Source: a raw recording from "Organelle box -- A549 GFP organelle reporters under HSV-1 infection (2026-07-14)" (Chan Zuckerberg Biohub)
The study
Live A549 human lung adenocarcinoma cells, each well carrying one GFP-tagged organelle marker, are left uninfected or given mCherry-tagged herpes simplex virus 1 (HSV-1) and imaged on a spinning-disk confocal.

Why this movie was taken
It is one of 32 infected fields (wells C6, D6) filmed with the ATP1B3 marker, alongside 17 uninfected fields (wells A6, B6), in a collection covering several organelle markers. Nobody chose it for what it shows. Virus was added at MOI 3. Four panels show one field: top left, GFP-tagged ATP1B3, a plasma membrane marker (maximum projection, which may not span the cells' whole depth); top right, label-free phase, one plane; bottom left, the virus's mCherry, which fills infected cells, one plane; bottom right, Hoechst (DNA), one plane. Six frames, at 0, 3, 6, 9, 12 and 15 h after virus addition; 0.351 µm per pixel. Fluorescence has fixed contrast with gamma 0.7, and the brightest parts can saturate. Bleaching, drift and focus are uncorrected. Cells can move, divide or detach unseen between frames.

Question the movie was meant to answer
Do the ATP1B3 signal, cell shape, nuclei and viral mCherry signal change over 15 h after virus is added, and if so when and in which cells?

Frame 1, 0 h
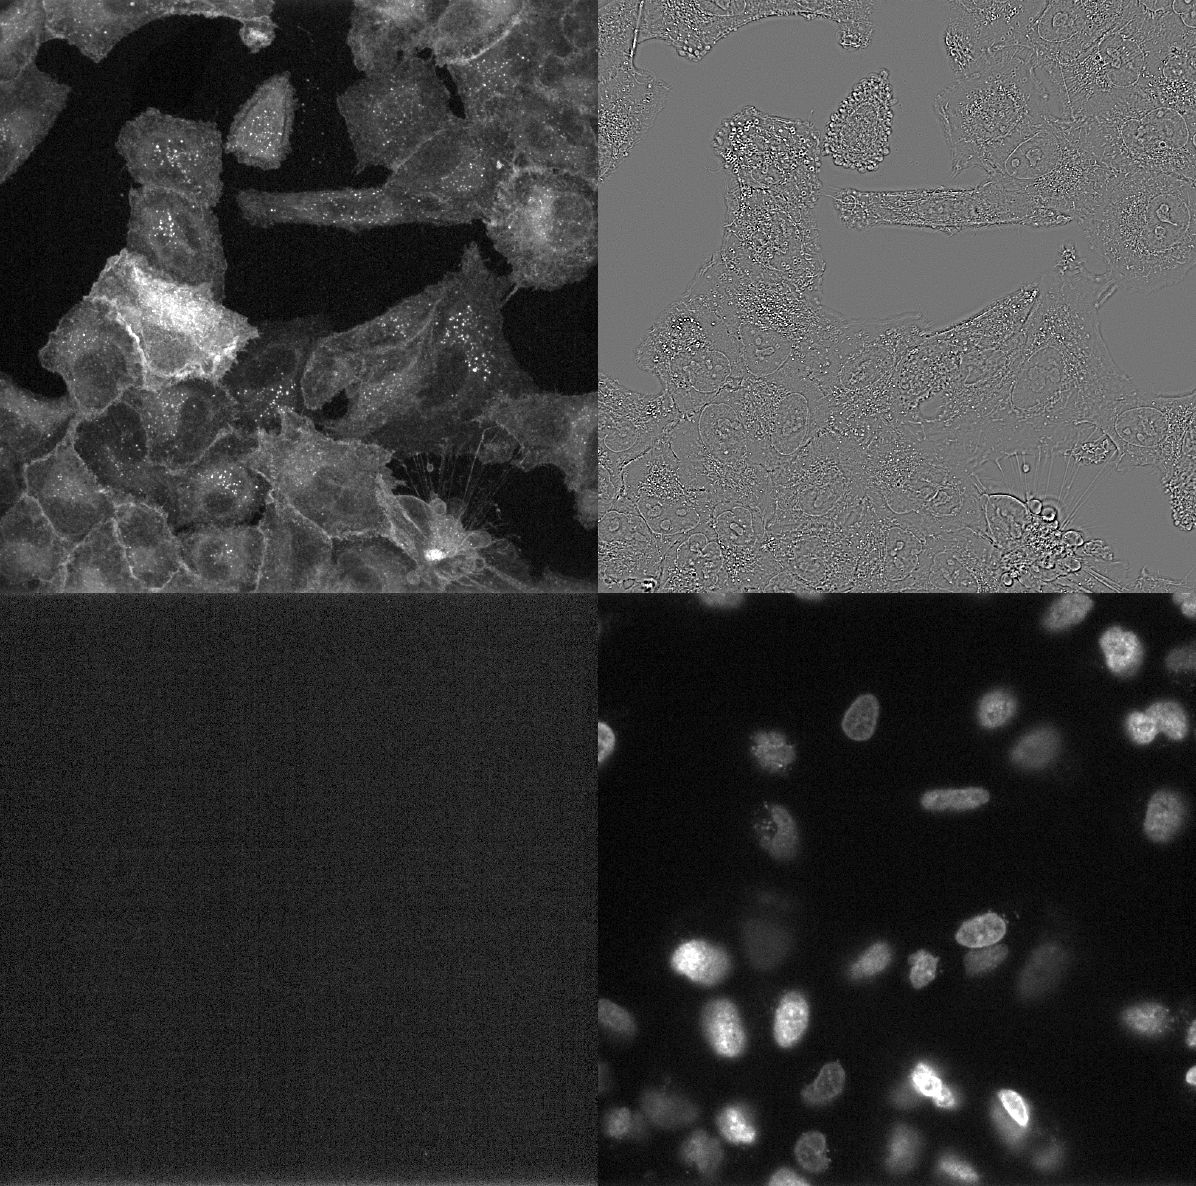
These A549 lung epithelial cells carry GFP on ATP1B3, the β3 subunit of the Na⁺/K⁺-ATPase, which helps the pump's catalytic α subunit fold and reach the cell surface, where the pump keeps sodium low and potassium high inside. The experiment asks how HSV-1 changes that surface. In other work, the virus fuses with the cell, delivers its genome to the nucleus, replicates there, displaces host chromatin and reshapes the cytoskeleton and membrane traffic. At MOI 3 most cells should receive virus, though not equally.

No cell yet shows mCherry above background, as expected before viral genes are expressed. Most cells are flat and spread, forming a patchy sheet with open gaps. ATP1B3 lines their contacts and ruffled edges, and also marks cytoplasmic puncta, probably endosomes or lysosomes handling internalised protein. One cell is far brighter than its neighbours, so expression already varies between cells. Nuclei are mostly oval with textured DNA, and phase shows nucleoli in many.

One cell at the lower edge of the sheet is already contracted and blebbing, tethered by ATP1B3-positive retraction fibres, with a small, intensely Hoechst-stained nucleus close by. It is probably dying, and too early for viral replication to be the cause, so later rounding alone will not prove infection.

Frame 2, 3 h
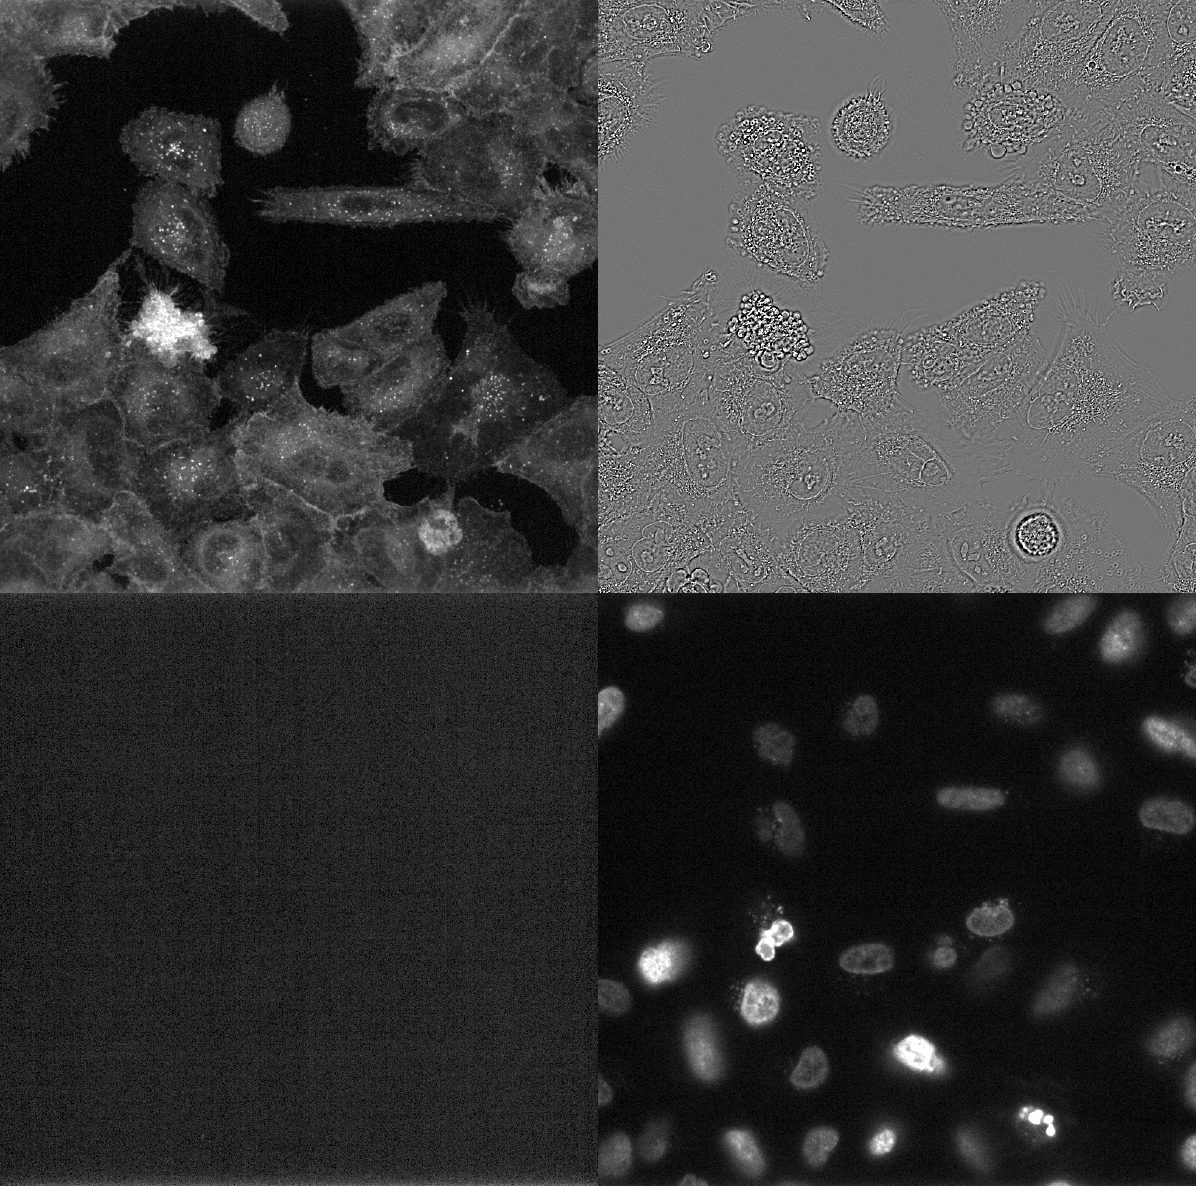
Cell death, not visible viral expression, is the clearest change: mCherry is still at background in every cell. The cell brightest for ATP1B3 has contracted into a cluster of blebs, held by retraction fibres, and its faint, broad nucleus has given way to small, intensely Hoechst-stained bodies with bright rims. Condensation against the nuclear edge followed by fragmentation suggests apoptosis. ATP1B3 stays bright there, probably because the same membrane is now folded into a smaller area. Across the other cells it is about a fifth lower, little more than in uninfected wells. The cell already dying at 0 h seems to have ended as a small round body with several dense DNA fragments.

The isolated upper cell has rounded, and a cell at the upper-right margin blebs strongly, yet both keep uncondensed nuclei, so they are contracting without clear death. Several free edges are now spiky, consistent with retraction.

Uninfected cells instead spread into their gaps over these hours, so an early viral effect on adhesion is plausible. Condensed nuclei occur in uninfected wells too, however, and the other infected fields examined have not retracted yet, so overexpression or stress could still explain these first losses.

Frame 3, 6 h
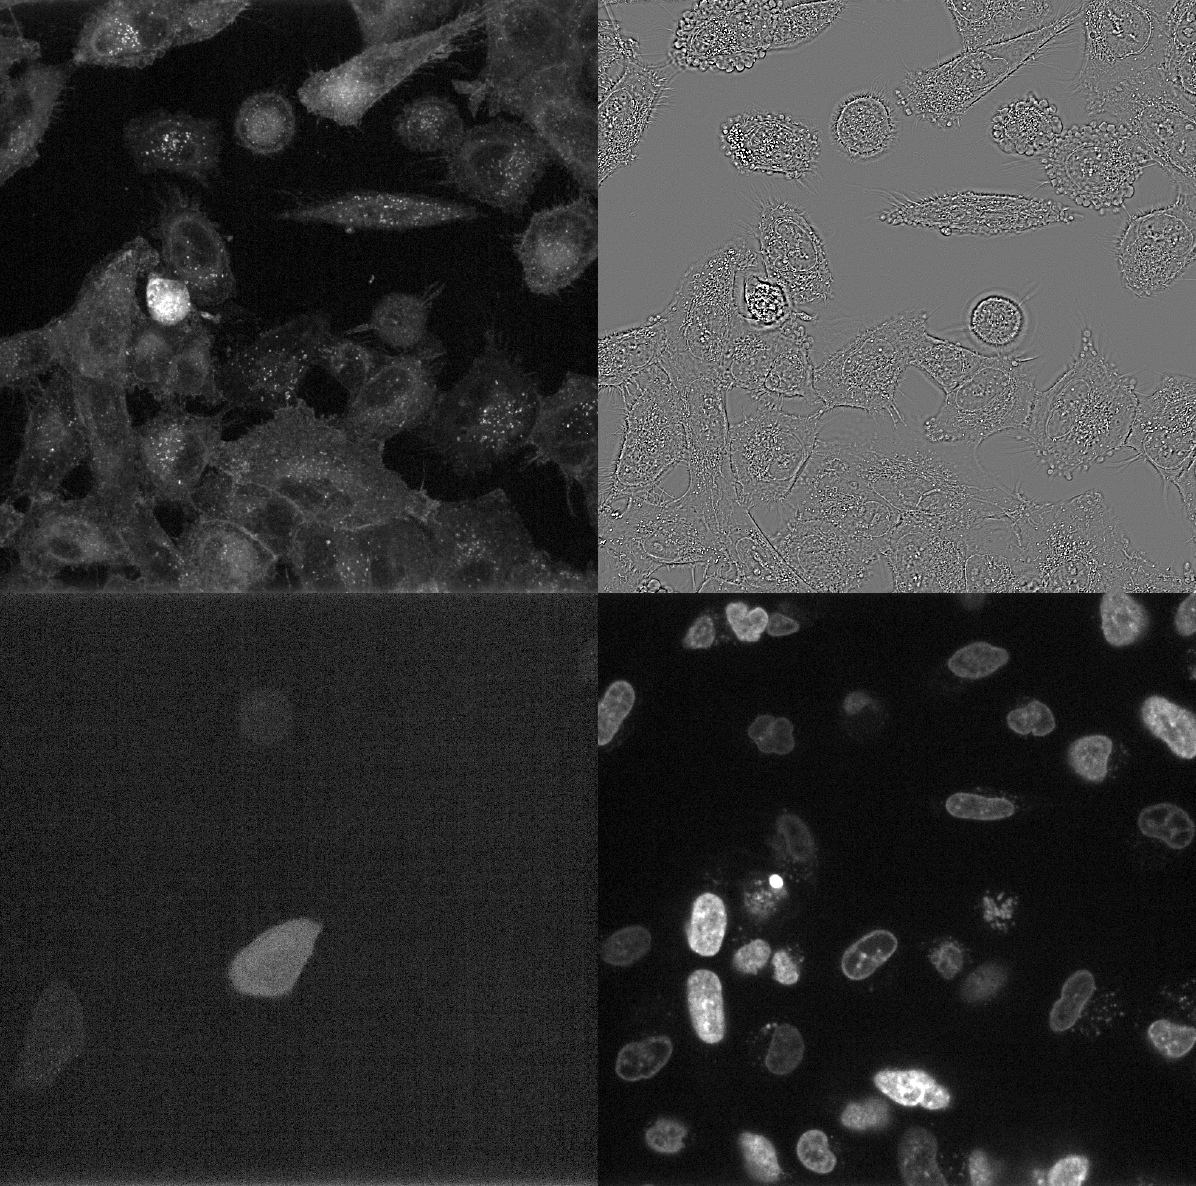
Viral gene expression is now visible, starting at different times in different cells. One spread cell beside a gap is filled with mCherry, and its nucleus has a DNA rim, a dark interior and a few bright foci. The flat lower-left cell is faintly positive with a similarly emptied nucleus, and a right-margin nucleus holds dark compartments without any mCherry above background. This fits HSV-1 replication compartments displacing host chromatin, and in the right-margin cell they precede detectable reporter.

The isolated upper cell, rounded by 3 h, now has faint mCherry, as does a cell cut by the upper-right edge. Rounding therefore preceded detectable reporter in the first, favouring an early viral effect there, but the brightest cell remains spread. Several mCherry-negative cells bleb and have lobed nuclei, perhaps infected below detection or stressed.

ATP1B3 has dropped to about half its starting level across the sheet, in cells with and without mCherry, while uninfected wells keep at least three-quarters. Bleaching alone is therefore unlikely to explain it; reduced synthesis or faster turnover may be starting, with puncta persisting.

A newly round, mCherry-negative cell holds clumped chromosomes, probably in prometaphase rather than dying. The apoptotic cell has compacted to one ATP1B3-bright body; the other dying cell has gone, probably detached.

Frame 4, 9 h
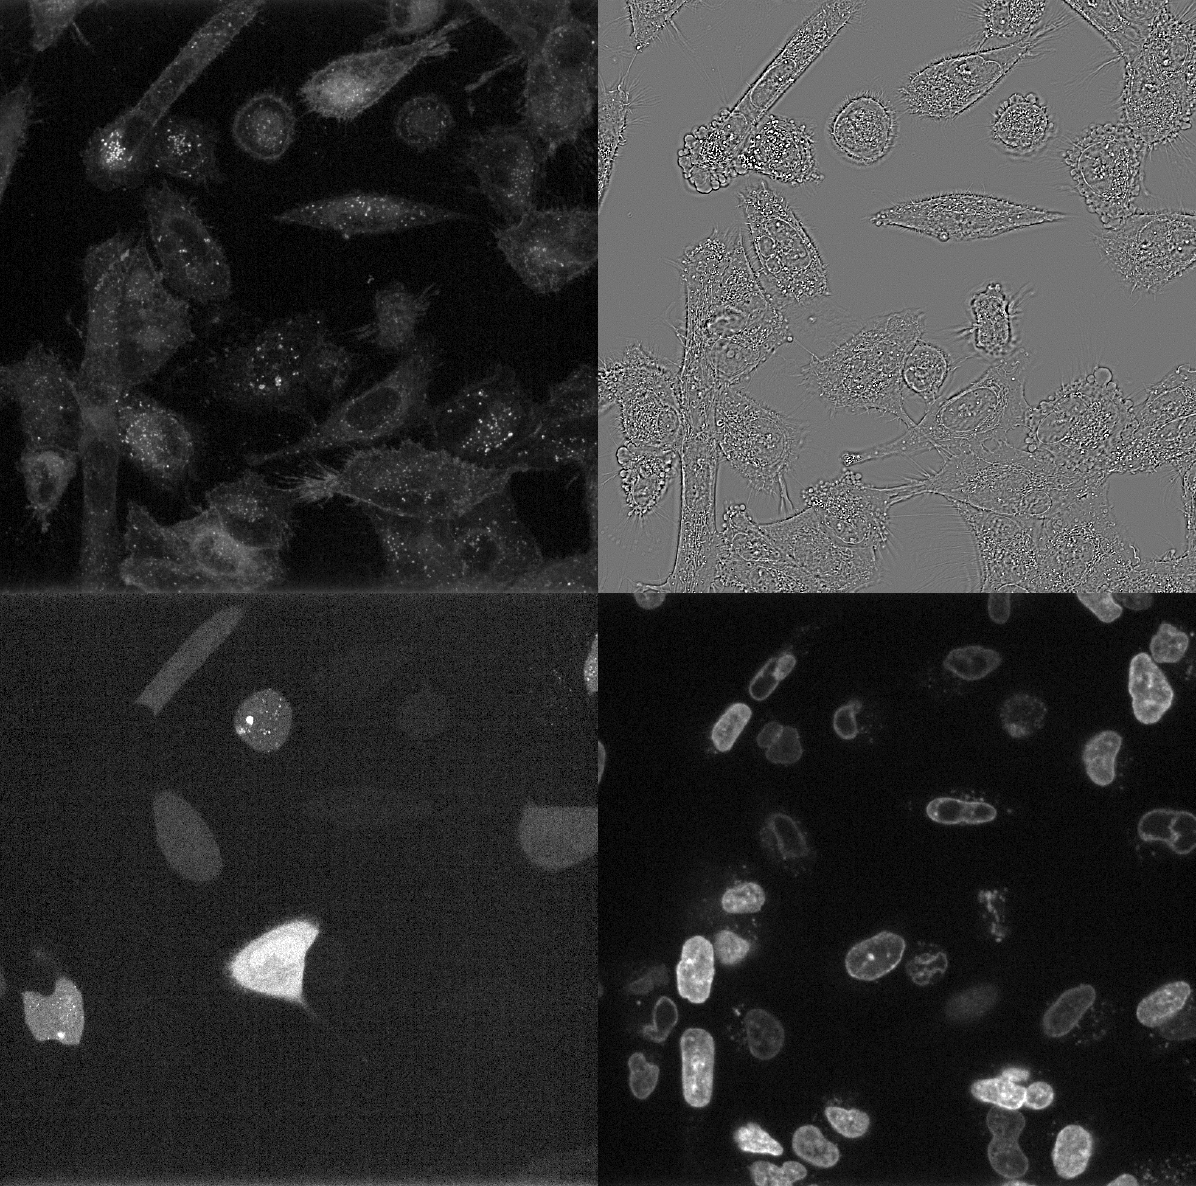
Infection is becoming visible in more cells, each on its own timetable: mCherry has intensified in the cells positive at 6 h and appeared in several more, including the tall oval cell, a rod-shaped cell near the upper edge and one at the right margin. It is barely above background in the spindle cell, the blebbing round cell at upper right and the round cell against the brightest cell. Large dark compartments bounded by thin DNA rims now mark several infected nuclei, probably where replicating viral genomes displace host chromatin. In the upper rounded cell, bright mCherry bodies lie mostly inside that emptied nucleus.

Reporter level does not track this remodelling. The spindle cell has a hollowed nucleus with almost no mCherry, while the brightest, still-spread cell retains more central DNA.

ATP1B3 still outlines cells but has fallen to about a third of its starting level, against two-thirds or more in uninfected wells. It falls in mCherry-positive and negative cells alike, so loss does not follow the reporter cell by cell. In other work HSV-1 degrades host mRNA and suppresses host transcription [PMC7925104], which could stop replacement of the marker.

The mitotic cell has narrowed but still holds scattered, condensed chromosomes, suggesting delay; the viral protein ICP0 is known to degrade centromere proteins [PMC3447814], but light or dye could also act. The apoptotic body has gone, probably detached.

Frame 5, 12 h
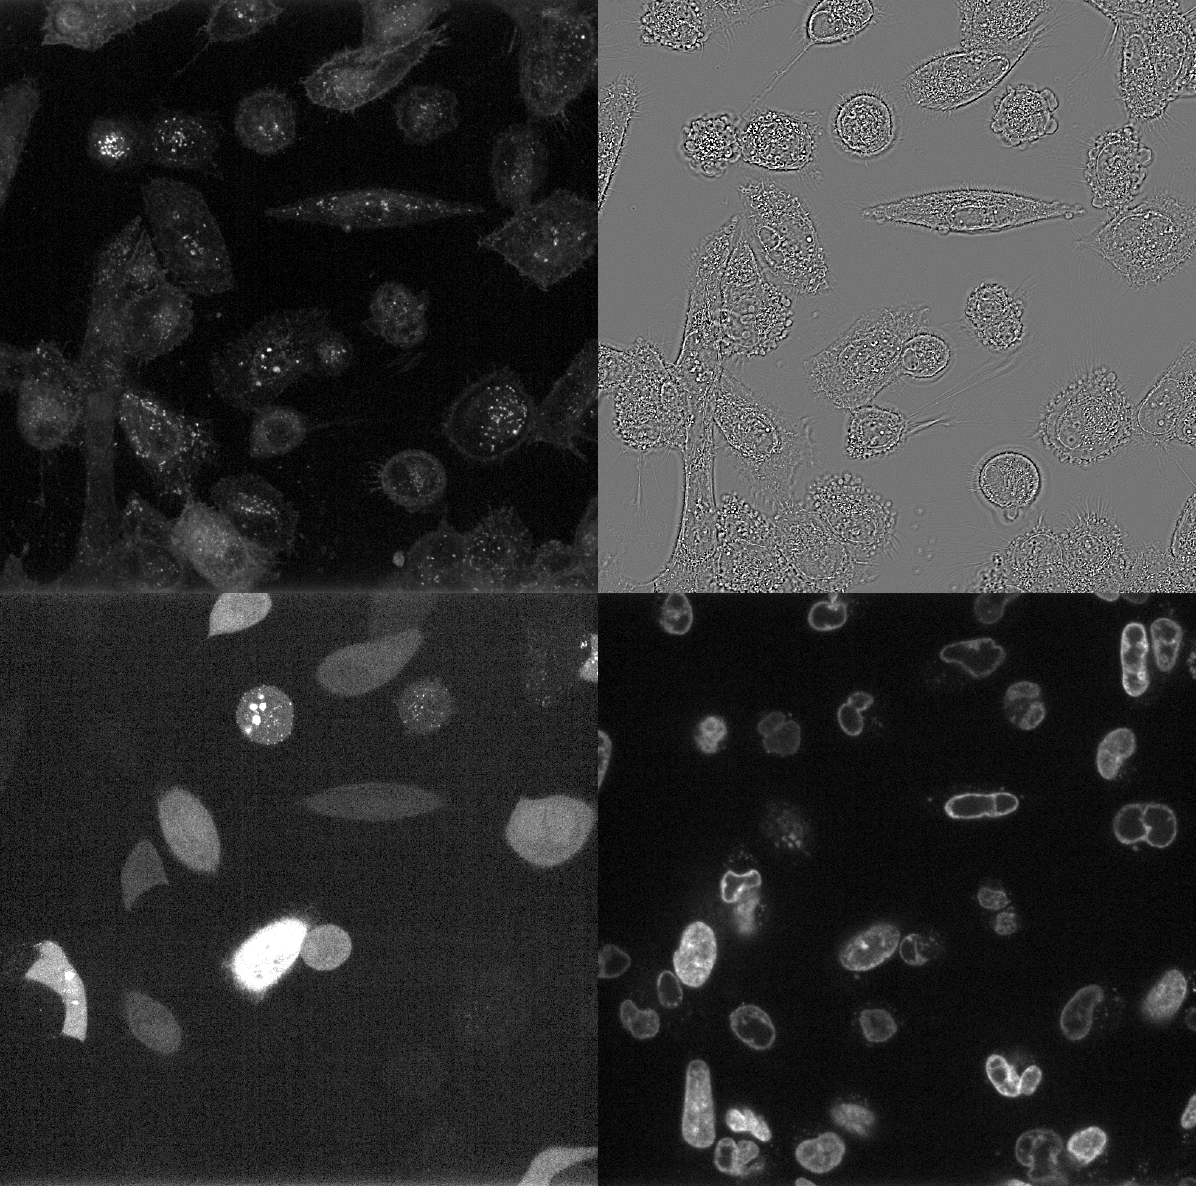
Infection is reaching more cells, and contraction is pulling the sheet apart, whereas uninfected cells close their gaps. The spindle cell, the blebbing round cell at upper right and several spread cells now have clear mCherry. The round cell against the brightest cell, hollowed at 9 h with barely detectable mCherry, is now strongly positive, so nuclear remodelling can run ahead of the reporter. At left, a newly positive cell's textured nucleus became a hollow DNA rim within three hours, while the brightest cell stays spread with more central DNA. In the upper rounded cell the bright mCherry bodies inside the nucleus have grown and multiplied.

The rod-shaped positive cell has shortened toward the upper edge, trailing a thin tether. Two lower-central cells have also rounded: one, with newly hollowed nuclear lobes, shows mCherry just above background, and the other shows none that can be separated from its bright neighbour's glow. Adhesion loss or actomyosin contraction probably drives this.

ATP1B3 persists on surfaces, spikes and puncta but is down to about a quarter of its starting level. Rounding should concentrate membrane, so the fall is hard to blame on shape.

The delayed mitotic cell now has two small, rounded nuclei in a two-lobed, blebbing body, so it probably exited mitosis; division and slippage with nuclear fragmentation both remain possible.

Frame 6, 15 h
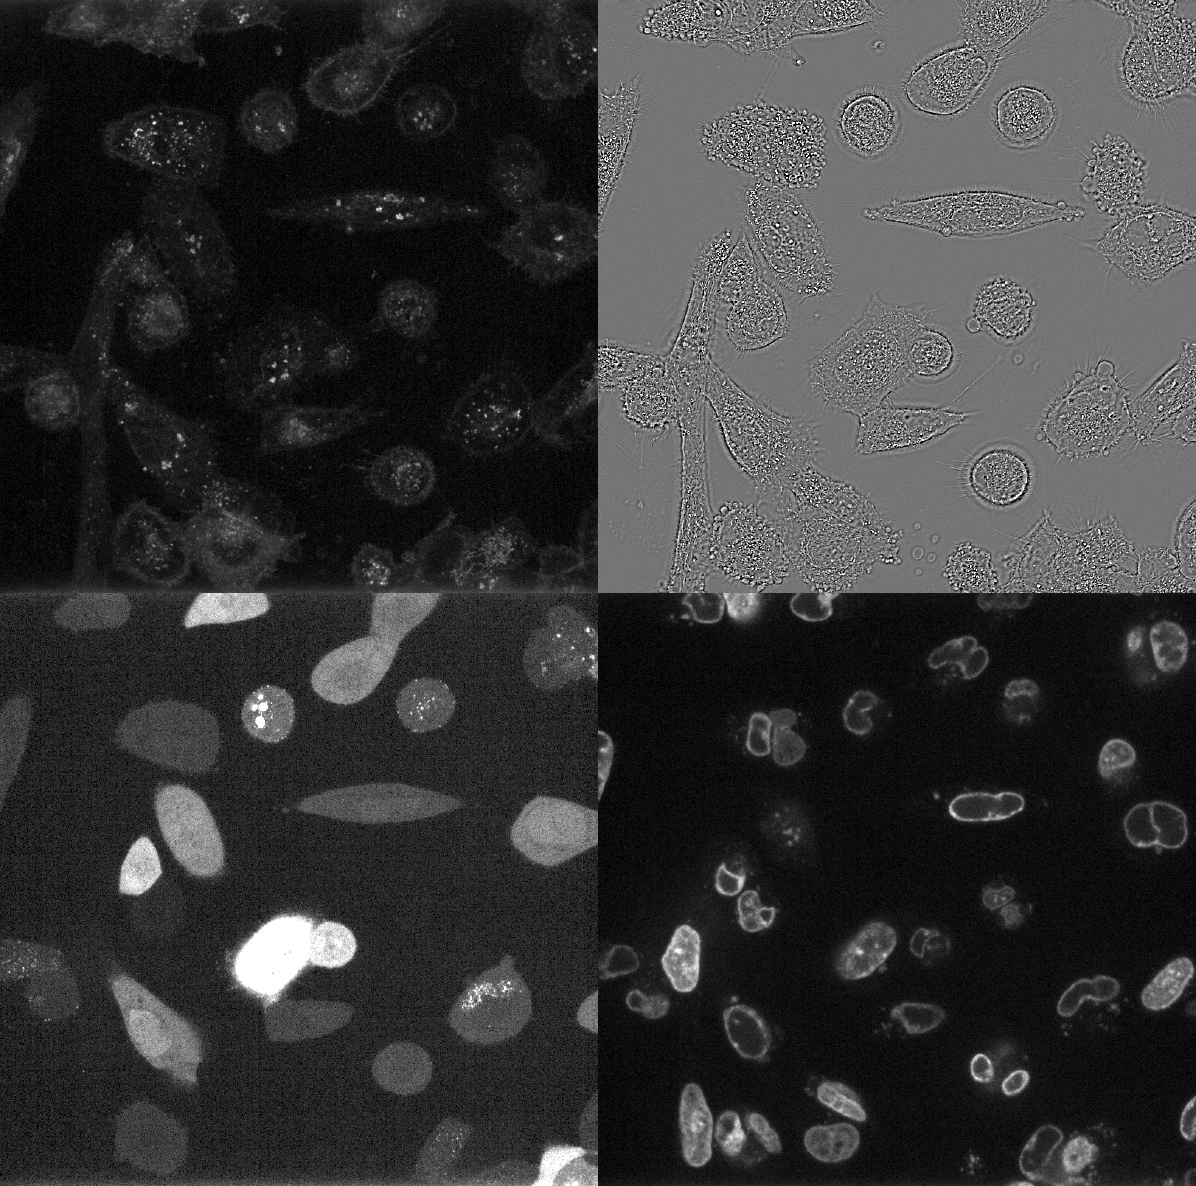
Viral expression now reaches most cells, but contraction is less uniform. The two lower-central cells that had rounded are now both clearly positive: one stays round with hollow nuclei, the other has re-spread into an elongated shape, so contraction can reverse in an infected cell. The upper-right round cell has lost its blebs, and the rod-shaped cell has widened back into contact with neighbours.

Two adjacent upper-left bodies, separate and with little or no mCherry at 12 h, now share one outline evenly filled by faint mCherry and containing at least two nuclei. Near the upper edge a teardrop-shaped cell and its neighbour, clearly unequal at 12 h, now have similar, continuous mCherry. Cell fusion is likely in the first and possible in the second, where overlap is not excluded. The tall oval cell keeps a dark gap from its neighbour. The crescent-shaped positive cell has gone, probably detached.

In the upper rounded cell and a lower-right cell, bright mCherry bodies lie almost wholly inside the hollowed nuclei.

The former mitotic cell is one round, mCherry-negative body with clustered nuclei, favouring failed division. The long left-hand cell remains negative with textured DNA. ATP1B3 is now about a fifth of its starting level, in both of these cells' dimmed surfaces and in mCherry-positive ones, while edges and puncta persist; uninfected wells still hold 60% or more, so infection, directly or through sick neighbours, probably drives most of the loss.

